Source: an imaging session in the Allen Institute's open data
# A motor cortex neuron that earns water out of step with its neighbours

For a quarter of an hour, one neuron in a mouse's motor cortex controlled the animal's water supply. Each time it fired hard, a lick port slid closer. The simplest way to drive such a cell might seem to be to excite the whole patch of cortex around it. This patch did something else. The controlling neuron was the least coupled of 36 recorded cells, and its neighbours surged together mainly when it had fallen silent.

The same patch drew a sharp line between two kinds of licking. When the mouse licked too early, at a dry port she could barely reach, two cells were strongly active, while the controlling neuron slackened and the port slowed. When she licked to drink, those two cells fell back and most of the recorded cells went quiet.

## The circuit and the task

Layer 2/3 of primary motor cortex combines input from sensory cortex and thalamus and passes it to the deeper layers that command movement. A brain–computer interface lets an experimenter choose which of its cells matters. In published work on this task, mice raise the activity of that "conditioned neuron" within tens of trials, while most nearby cells change little (Daie and colleagues, 2026 preprint, PMC12991118).

Here the mouse was a head-fixed, three-month-old female. Her cortex expressed the red calcium indicator jRGECO1a, and 36 hand-picked cells, presumably excitatory, were imaged 19 times a second, 125 µm deep in a field half a millimetre wide. She had also been prepared for imaging noradrenaline axons, but no axon signal is examined here. How much training she had already had is unknown.

A tone opened each trial. Whenever the conditioned neuron glowed about 50% above its resting level, the port advanced in steps of 0.7 mm. Eleven steps within ten seconds brought it into the reward zone, where the next lick released water. The threshold never changed. The mouse succeeded on 64 of 87 fully imaged trials. Only licks that touched the port were logged, and none for half a second between trials.

Activity is given below as fluorescence in percent above each cell's resting level; noise alone gives a silent cell several percent. Four cells were busy, with 9 to 15 calcium transients a minute: the conditioned neuron, two "dry-lick cells" and a "first-sip cell". The other 32 were sparsely active, typically with two transients a minute. In the figures, dotted lines mark session averages and coloured bands show standard errors.

## The neighbours surge when the conditioned neuron is silent

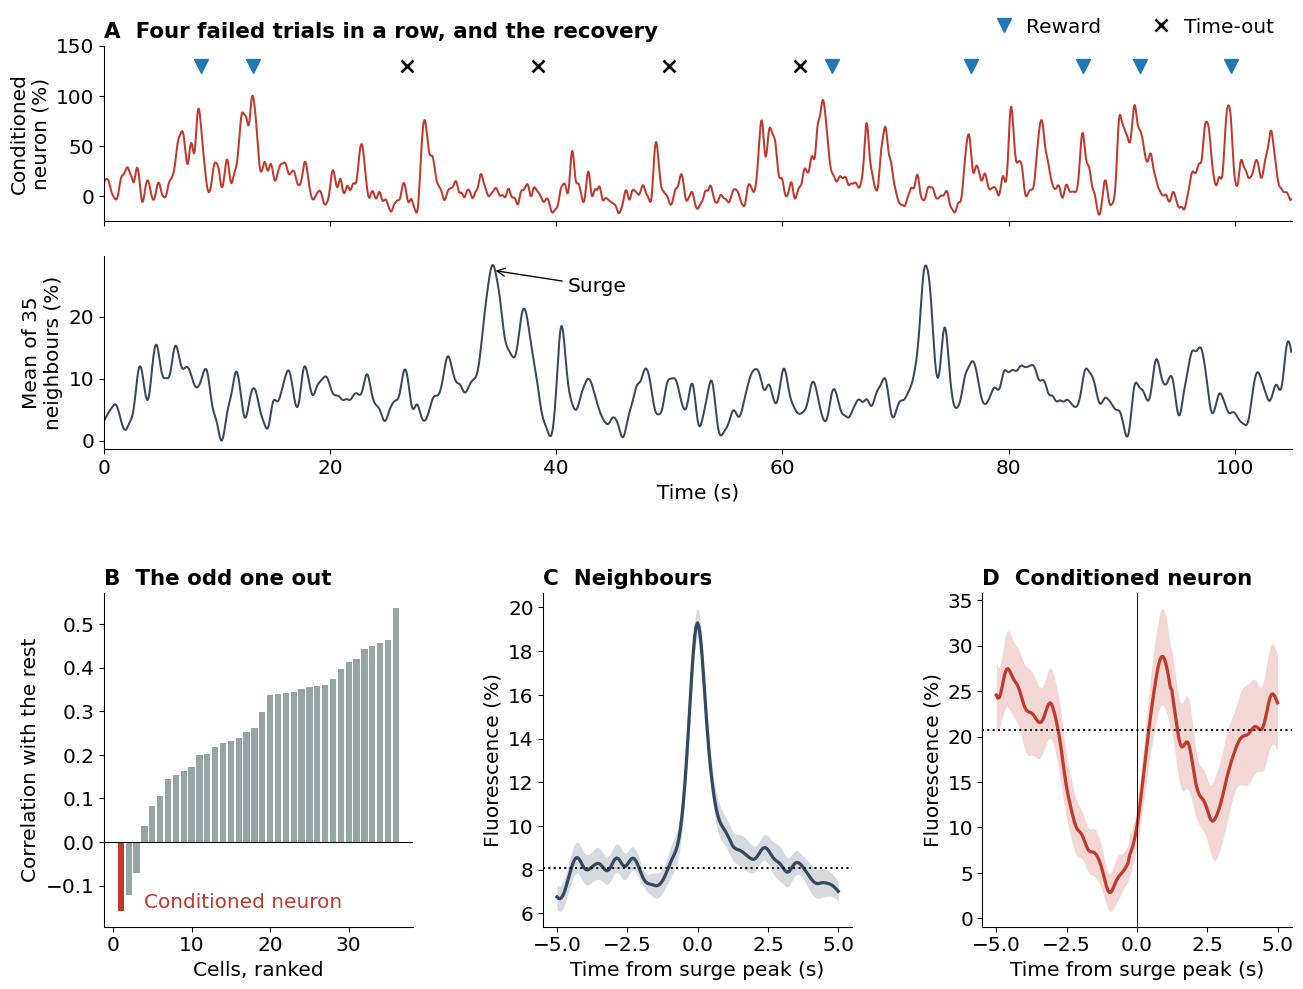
Most cells tended to rise and fall together. The typical neighbour had a correlation of +0.30 with the rest of the population. The conditioned neuron's was −0.16, narrowly the lowest of all and similar in both halves of the session; chance lay within about ±0.10. Thirteen neighbours were reliably opposed to it and five reliably moved with it. None rose significantly in the run-up to reward, when the conditioned neuron was doing most of its work.

The opposition was clearest in 33 population surges, each lasting a second or two. Independent cells would have produced about one. A typical surge strongly recruited five cells, and the largest recruited 14. In the two seconds before a surge peaked, the conditioned neuron averaged 6%, against 21% over the session. It was below its average before 31 of the 33 surges, and the silence held when compared with the same moments of other trials. Within about a second of the peak it had recovered.

That order suggests that the neighbours restart the cell, but a burst followed only 10 of the 33 surges, no more often than it followed any quiet stretch. Surges came twice as often in failed trials as in successful ones, 3.6 against 1.8 a minute, a borderline difference. Four of the five largest fell within runs of failure. They did not look like jolts of the brain, whose sideways motion was smaller than usual at those times; motion in depth was not measured.

The overall opposition is modest and slow. It lay in swings with cycles of ten seconds or longer (−0.38), while faster fluctuations were on average unrelated (+0.02). Allowing for trial events, licking or brain motion left the overall figure between −0.11 and −0.15, but far from any licking it shrank to within chance.

In rat motor cortex, the neurons most closely tied to body movement are weakly coupled to the local population (Nature Communications, 2019, PMC6450901). The four least coupled cells here were the four busy ones, so weak coupling need not be a product of conditioning. Background light from surrounding fibres could inflate the coupling of quiet cells, but would not readily make a busy cell's coupling negative. My guess is that the conditioned neuron belongs to one posture or action, and the surges to others that the mouse tries when the port stalls.

## Success came and went

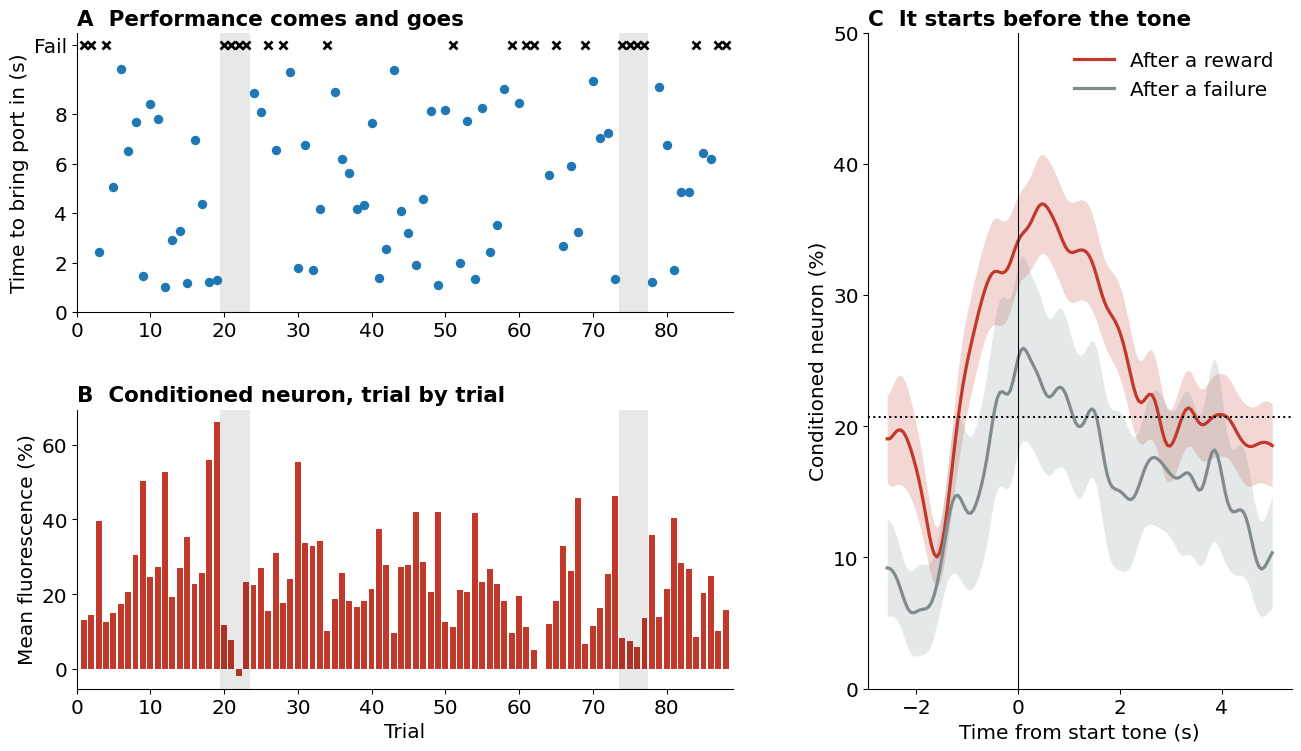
The conditioned neuron averaged 17% over the first six trials, of which three succeeded. Over the next thirteen it averaged 31%, and all succeeded. Only the first-sip cell grew comparably; no other neighbour gained much more than one percentage point.

Then, straight after its two most active trials, the cell collapsed and four trials failed in a row. It recovered to deliver rewards on 31 of the next 35 trials, and sagged to 17 of the last 29, which included a second run of four failures. During the two lapses (grey stripes) it produced 6.5 transients a minute, against 15.7 at other times, a drop that failure almost requires. The sparse neighbours did not fade with it, producing 3.2 a minute against 2.3. The lapses were therefore neither a general shutdown of the cortex nor a loss of the image.

These stretches were marked out after the fact. From the first lapse onwards the cell averaged 20%, little above where it began, and across the whole session trials grew no faster. The early gain resembles the rapid, selective learning reported for this task. But a gain that can vanish in one trial and return within a minute looks more like an input being switched on and off than like a lasting change in the cell's own synapses. Changing engagement could produce the same record without any new learning.

## After a reward, the cell starts before the tone

After each reward the rig waited for the conditioned neuron to fall briefly quiet, which deepens the dip in the figure, and sounded the tone 1.5 seconds later. On 49 of 64 occasions this put the tone 3.1 seconds after the water. The cell did not wait for it. From 13% during drinking, it was halfway to its next peak a full second before the tone. It averaged 30% before the port had even been withdrawn. The first second after the tone brought it to 36%, an increase too small to distinguish from chance.

The early rise clearly exceeded the session average, though only narrowly the 24% of the surrounding half minute. It came mainly from the first half of the session; in the second, the cell averaged 24% before the tone and 38% after it.

The cell rose no sooner when the drinking bout ended early, which argues against simple release from licking. After failures it also climbed before the tone, but only from about 6% to 18%, near its usual level. The mouse went on to succeed on 80% of trials after a reward and 57% after a failure, a borderline difference.

Good timing bought speed more than success. Replayed through a model of the port, the cell's activity completed 13 trials in about two seconds or less, close to the 15 observed. The same activity shifted against the trial clock completed only about five that quickly. Yet the modelled success rate fell only from 67% to 62%. The cell was active enough to win most trials whatever its timing.

The second after the tone lifted no neighbour significantly above its average, and several dipped below it. No cell detectably marked the silent moment when a trial timed out. Daie and colleagues found that learning changes the connections of neurons active before the trial begins. Here the conditioned neuron was itself active in that period. It may have been anticipating a predictable tone, or rebounding at a fixed delay after reward; with an almost constant interval, the two cannot be separated.

## Reward brings a brief flurry and then a hush

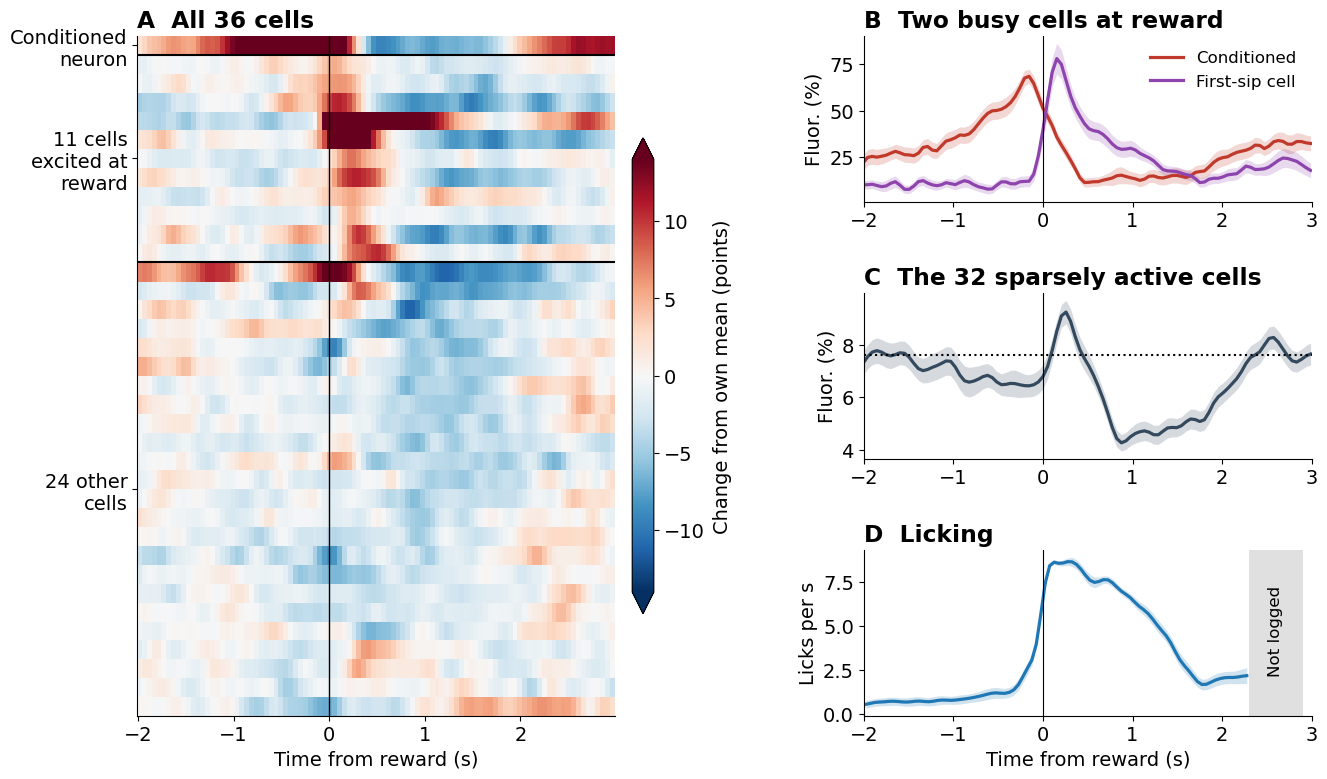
The conditioned neuron peaked 0.2 seconds before water, as the rule of the task nearly requires. In the following half second, 11 of its 35 neighbours were excited, most by only a few points, and about eight dipped. The excited cells peaked in a fairly consistent order, from 0.05 to 0.5 seconds after the rewarded lick. Random halves of the trials agreed on that order with a rank correlation of about 0.75.

A much broader suppression followed. From about 0.7 to 2 seconds after reward, 21 of the 35 neighbours fell significantly below their averages, and only the first-sip cell stayed significantly above. The sparse cells halved their rate of transients, from 2.4 to 1.2 a minute; discounting their shared dimming, which may be background light, left a fall of about a third. The hush began while the tongue was still working about seven times a second, and it was as deep at the end of the session as at the start.

Tongue movement alone does not explain it. The sparse cells averaged 7.9% during trials when the mouse was not licking, 6.9% during dry licking and 5.0% during drinking. Dry licking displaced the brain more than drinking did, 0.8 against 0.5 µm, yet dimmed the cells less. Allowing for measured motion left the hush almost unchanged.

One candidate mechanism is local inhibition, since inhibitory neurons in mouse motor cortex are known to respond to reward (eLife, 2022, PMC8856656). Another is the withdrawal of excitation as the body settles and brainstem circuits take over rhythmic drinking. Neither was measured here.

## Two cells distinguish trying to drink from drinking

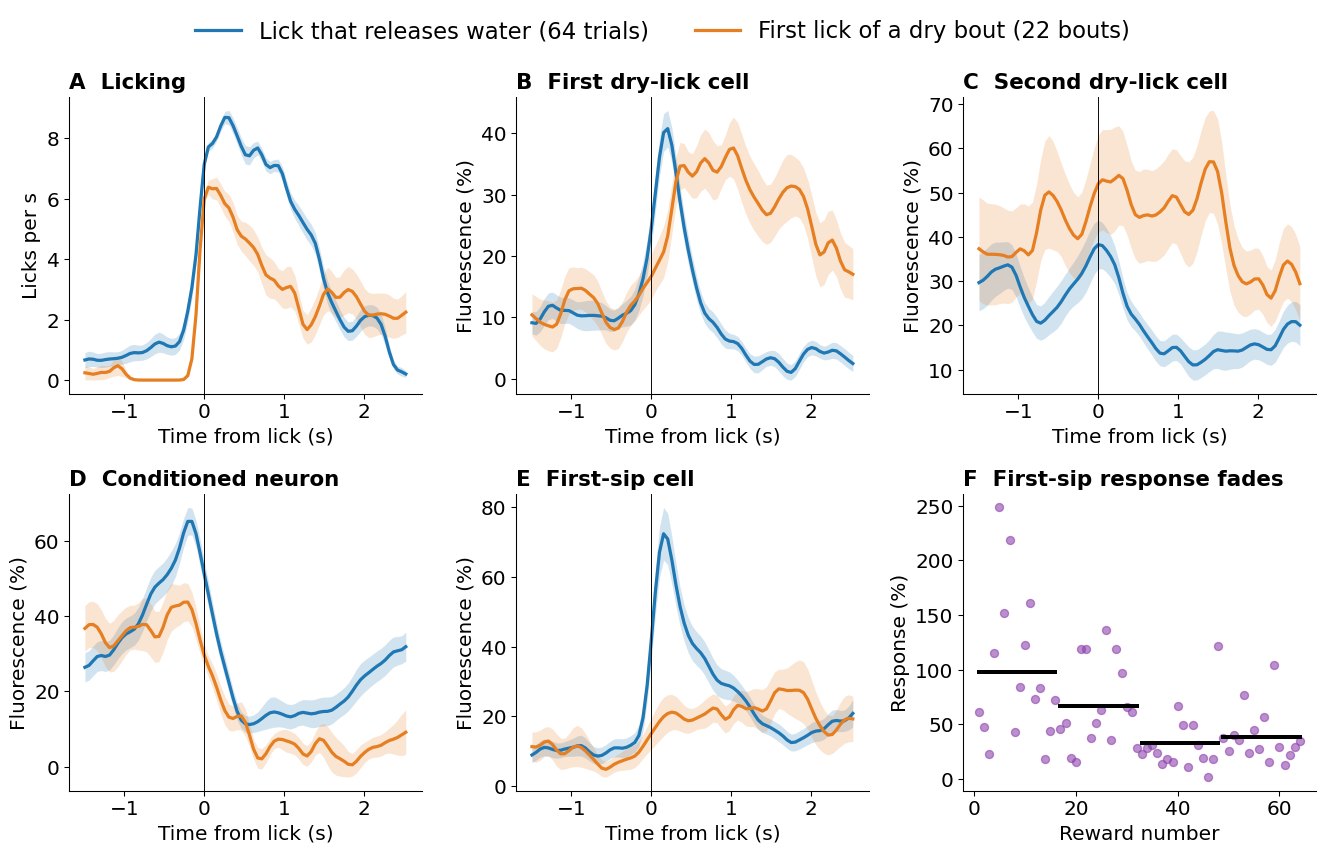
About a quarter of all licks, 264 of 1,086, touched the port while it was still one to three steps short of the goal. These dry licks were slightly slower than drinking licks, at intervals of 158 against 136 milliseconds. The cortex treated them very differently.

The first dry-lick cell averaged 35% during dry licking, 6% during drinking and 8% when the mouse was not licking. It switched on at the start of either kind of bout. If water came, it peaked at 0.2 seconds and shut off, even as licking reached its fastest. If none came, it stayed on for about two seconds. The second cell, already raised before the first contact, averaged 48% during dry licking, 18% during drinking and 22% otherwise. Both kept their preference in the early and late parts of the session. Seven more cells leaned significantly the same way, and one or two leaned weakly the other way.

Mere nearness of the port did not excite either cell. The second seemed to care about the length of the reach, averaging 62% when the port was two or three steps short and 34% when it was one step short. The first was indifferent to that distance, at 36% and 34%. It also stayed off during the last licks of a drinking bout, when little water presumably remained, so a dry spout alone may not be enough to drive it.

Brain motion is a real rival here, because straining for the port moved the tissue. The first cell averaged 29% when the brain shifted the same way with no lick logged, though also 27% during dry licks with no such shift. Removing everything that measured motion could predict left a little under 60% of each cell's response. The likeliest reading is that these cells take part in aimed, effortful licking, or in the bracing that accompanies it, and drop out once drinking becomes automatic. They could instead signal water that is expected but not yet found. Dry licks were always the longer reaches, so this session cannot decide.

## The port slows when the mouse licks too early

The conditioned neuron slackened during dry licking. With the port in its last three positions, the cell averaged 12% while the mouse licked and 28% while she held back. Its fluorescence began to fall just before the first dry contact and was low within about half a second, much as at reward.

Some of this is built into the comparison. Licks tend to follow a burst that is already ending, and a bout stays dry only if the cell fails to finish the job. A fairer test compares moments with the same port position and the same time since the last step, whatever happened next. The port then advanced 1.0 steps a second during licking and 1.7 without it. That is a slowing of about 40%, with a plausible range of 20% to 60%. It was detectable only within 0.6 seconds of a step, so licking may either cut a burst short or simply mark its end.

Any cost was mostly delay, since 42 of the 47 trials with dry licks still ended in water. Fifteen of the 23 failures stalled before the port came within reach; five of the other eight involved dry licking.

The task may thus contain a conflict. The neuron brings the port near, the near port invites licking, and licking accompanies a drop in the neuron's output. Competition between the action that drives the cell and the action of licking would explain this, perhaps through shared inhibitory neurons. The exclusion was not absolute: on several early trials the cell fired strongly right through drinking.

## The strongest reward response starts too soon for taste, and it fades

The first-sip cell averaged 59% in the half second after the rewarded lick, against 19% at the start of a dry bout. Its rise was half complete within one imaging frame of that lick, about 50 milliseconds. It responded even when the mouse was already licking, and then seemed to start before water was released. The port typically arrived only 80 milliseconds before the lick, and the rise was timed equally well to either event.

That leaves almost no time to taste water. The port's arrival, firm contact with it or the command for that particular lick are better candidates for the trigger. Nor was the cell exclusive to reward, since sustained dry licking raised it to about 25%.

Across successive quarters of the 64 rewards, its response ran 98%, 67%, 33% and 39%. Meanwhile the mouse's licks per reward fell from 15 to 9, as expected if her thirst was easing. The first dry-lick cell's response at reward declined much less, from about 39% to 31%.

Satiety or habituation is the natural explanation. Excitatory cells in motor cortex are known to lose their reward responses over days of conditioning (the same eLife study), and this could be a faster version. However, the cell's response did not track licking from one trial to the next once their shared decline was removed. Its large transients away from reward also became rarer, from 39 in the first half of the session to 12 in the second. Its resting brightness fell about 10% while the field drifted about 6 µm. The cell may have been losing drive in general, and drift may have contributed.

## What this patch of cortex seems to do

In this one session, the circuit moved through a repeating series of states. The conditioned neuron rose around the start of the trial and pulled in the port with little visible help from its neighbours. Near the goal, it often gave way to cells active during reaches for the water. The rewarded lick brought a half-second flurry, most of the patch quietened during drinking, and the conditioned neuron rose again.

My interpretation is that the interface had tapped one of several competing action patterns already present in this cortex. Quick success would then depend on entering that pattern early and staying in it despite the urge to lick. With one mouse, 36 selected cells and no record of her limbs, face or pupil, that remains a hypothesis. It predicts that video would reveal a consistent movement with the neuron's bursts, and different movements with its neighbours' surges.

